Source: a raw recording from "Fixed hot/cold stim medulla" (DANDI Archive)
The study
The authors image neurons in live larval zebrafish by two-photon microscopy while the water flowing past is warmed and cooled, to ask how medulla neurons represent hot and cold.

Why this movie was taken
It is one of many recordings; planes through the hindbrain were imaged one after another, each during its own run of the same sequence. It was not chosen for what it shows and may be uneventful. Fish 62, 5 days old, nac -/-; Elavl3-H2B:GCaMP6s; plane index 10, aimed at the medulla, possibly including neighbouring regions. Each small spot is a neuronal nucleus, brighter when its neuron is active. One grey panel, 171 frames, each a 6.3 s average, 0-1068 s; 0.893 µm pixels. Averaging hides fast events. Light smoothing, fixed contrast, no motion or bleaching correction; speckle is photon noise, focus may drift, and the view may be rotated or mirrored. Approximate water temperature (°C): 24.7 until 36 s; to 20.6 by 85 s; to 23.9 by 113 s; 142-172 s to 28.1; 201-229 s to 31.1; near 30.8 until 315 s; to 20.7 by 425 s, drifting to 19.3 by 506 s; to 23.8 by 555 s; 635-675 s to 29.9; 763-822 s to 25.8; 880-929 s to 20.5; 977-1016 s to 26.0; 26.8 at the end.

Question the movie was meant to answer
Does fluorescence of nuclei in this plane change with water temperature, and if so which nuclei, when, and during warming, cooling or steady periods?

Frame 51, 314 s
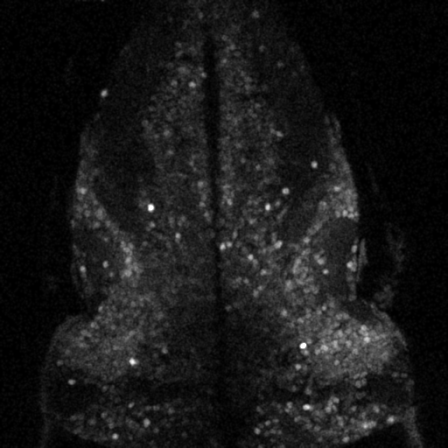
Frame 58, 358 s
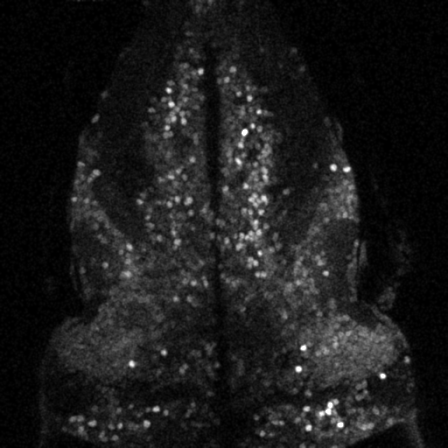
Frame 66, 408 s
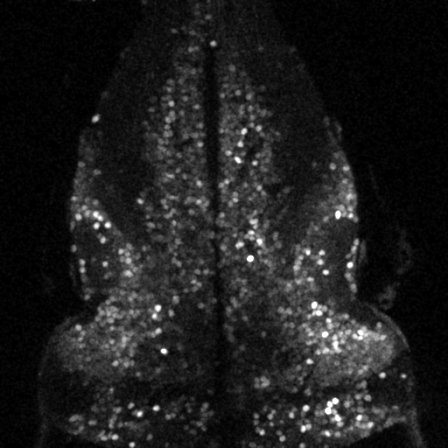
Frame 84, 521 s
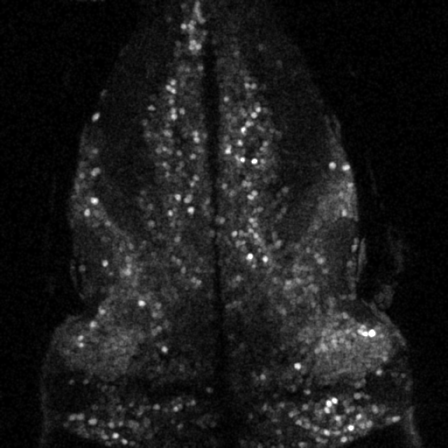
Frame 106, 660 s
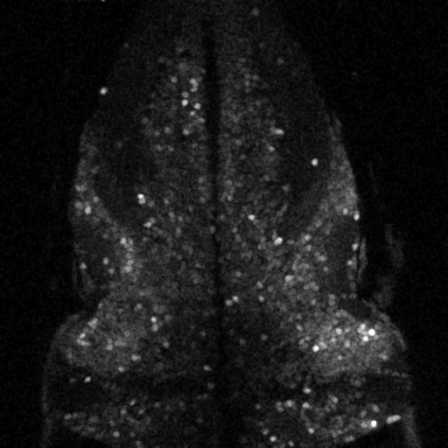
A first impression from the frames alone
One or two nuclei per side stay bright between episodes in both hot holds and go out early in cooling. Seen: at 270, 302 and 314 s, when most of the medulla is dim, one nucleus in the weaker side's cluster stays very bright. It is gone at 333 s, only about 18 s into cooling and still near 29 °C. At 760 s, in the second hot hold, a nucleus at what looks like the same position is again the brightest in that cluster, opposite a bright pair on the other side, and it has dimmed by 792 s. A counterpart on the stronger side outlasts it at 333 s. The nucleus that lights up in temperate water (107, 660, 829, 1005, 1068 s) seems to be a different, adjacent one. Inference: a few tonic heat cells, each perhaps with its own temperature range, may sit inside a cluster whose other members only join episodes. The notes treat the cluster mostly as a unit. A thermal focus shift that swaps one nucleus for its neighbour is the main rival.

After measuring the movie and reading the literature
A few hindbrain cells stay on in heat
In one young zebrafish, 2 of 247 measured hindbrain cells, one on each side, stayed clearly bright between their neighbours' flickers in both hot spells; a third cell, and some cells in two other fish, lit up only after tens of seconds of heat and were still lit as the water began to cool.

Missing tests first. No adjacent plane, axial registration or tail record exists here, so focus and behaviour cannot be fully excluded; and in most fish a large share of late heat gain cannot be told from a change of the whole image.

What is seen is clear. Most medullary nuclei in this larva brighten in short bouts while the water stays near 30-31 C. Two do not fall back: of 247 nuclei in the columns, only L and R, one per side and roughly mirror-placed, exceed 40 units in the bout troughs of both holds. In hold 1 they stand near 120-130 while 23 cluster neighbours reach at most 20; in hold 2 the contrast shrinks to 75-91 against at most 41. L is near baseline at 327 s and again at 792 s. The temperate-water nucleus is another cell 11 um away.

Details change. The 'bright pair' is R and a more bout-like neighbour. The cell blazing at 333 s is mainly a third, U, which waits almost a minute into the hold.

Tonic heat activity is the best reading for L and R. A prompt heat term beats all shifts with three image components, but only about equals the largest shift with six or ten. Separate temperature ranges are not supported: L goes off at 30.3 C once and 28.6 C once. U tracks time in heat: a 45 s lag survives even ten image components, though its held-out fit is unstable across lags. Accumulation is inference; nothing here shows the mechanism.

In other fish, 4 of 5 late nuclei in fish 88 and 4 of 10 in fish 95 are dim at the hottest moment, bright 35-65 s later and still bright at 325-340 s. Fish 90 gives 0 of 4, fish 71 and 76 no candidates. Late gain chosen in hold 1 recurs in hold 2 in every fish but 76. Gains outnumber losses, yet some losses recur too, as focus would predict.

Could processing make this? The movie is one optical plane, with no projection. Averaging over 6.3 s hides fast firing, so 'tonic' may be rapid bursts, but averaging and fixed contrast cannot create selective brightness in two holds. Uncorrected focus movement could, and is the main rival.

Nearest opened paper: PMC10310322, which sorts zebrafish neurons by temperature feature over 10 s; the review PMC11105118 mentions integrating neurons. What remains is where and how long: hold-long and delayed cells in medulla. The most relevant circuit paper was closed to me.

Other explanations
1. Heat-driven focus shift. The static image really changes and does so alike in both holds (fish 62 reference-late 0.825, reference-reference 0.946; fish 95 0.542, 0.846). Selecting on hold 1 alone, gains over 30 against losses were 23/6, 47/11, 27/1, 15/0, 50/7 in fish 62, 71, 88, 90, 95; entry of constantly bright cells should give comparable losses. But some losses recur (fish 62 2 of 6, fish 71 7 of 11), and gains are easier to detect. About 15% for L, 25% for R and U, higher for unexamined cells elsewhere.
2. Population bouts alone: about 5%, contradicted by trough amplitudes.
3. Tissue or chamber temperature lagging the record: about 20% for delayed cells. Most hot-selective nuclei in fish 62 fit best with no lag (23 of 37), but only 27 of 64 in fish 95, 12 of 70 tested in fish 90 and 0 of 11 in fish 88, so a modest shared lag there is not excluded.
4. Behaviour or arousal building up in heat: about 20% for delayed cells; untestable, no tail record.
5. Slow nuclear indicator: unlikely for L, which falls 126 to 31 in one frame.

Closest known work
PMC10310322 (opened, passages), the nearest: H2B:GCaMP6s, 25 larvae, heat stimuli, single-cell classes; slow heating and cooling classes enriched in forebrain, a fast heating-rate class almost only in hindbrain, a cold-excited class in hind- and midbrain. Same: neurons sorted by temperature feature and timescale. Differs: random sine-wave heat and 10 s history, which the authors say may be too short. Left as new: hold-long medullary cells beside bout-like neighbours, and delays of tens of seconds.
PMC11105118 (review, opened, passages): zebrafish neurons for temperature, its change, and integration over successive fluctuations; slow preoptic encoding. Integration as such is therefore known; place and hold-long course differ.
PMC12151342 (opening section): sensorimotor feedback and heat; no match for hindbrain, medulla, persistent or sustained.
PMC5985529 and PMC10849091: attempted, not in the open collection; PMC5985529, the heat-swimming circuit model, is probably the most relevant and stays unread.

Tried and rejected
Non-circular test, selected on hold 1 and read in hold 2: 19 of 23 (fish 62), 37 of 47 (71), 20 of 27 (88), 7 of 15 (90), 46 of 50 (95) recur, each above background; fish 76 fails, 85 of 198 against 269 of 650 others (p 0.74), so there the measure reports drift or noise.
Lag against image change in these recurring cells: a 45 s term beats 95% of shifts after 5 image components in only 10 of 19, 11 of 37, 8 of 20, 5 of 7 and 25 of 46. About half or more of late gain is therefore not separable from image change.
Median held-out benefit of a lag over hot-selective nuclei is about zero.
Fish 62's 37 hot-selective nuclei do not exceed the largest circular-shift count, 59, so that total is not used.
Swapping of neighbours by focus: rejected for L, open for R.
Not runnable: adjacent planes of this fish, axial registration, tail movements, holds of varied length.
Corrected from my first draft: fish 90 does not pass the strict test, and fish 71 does show late gain.

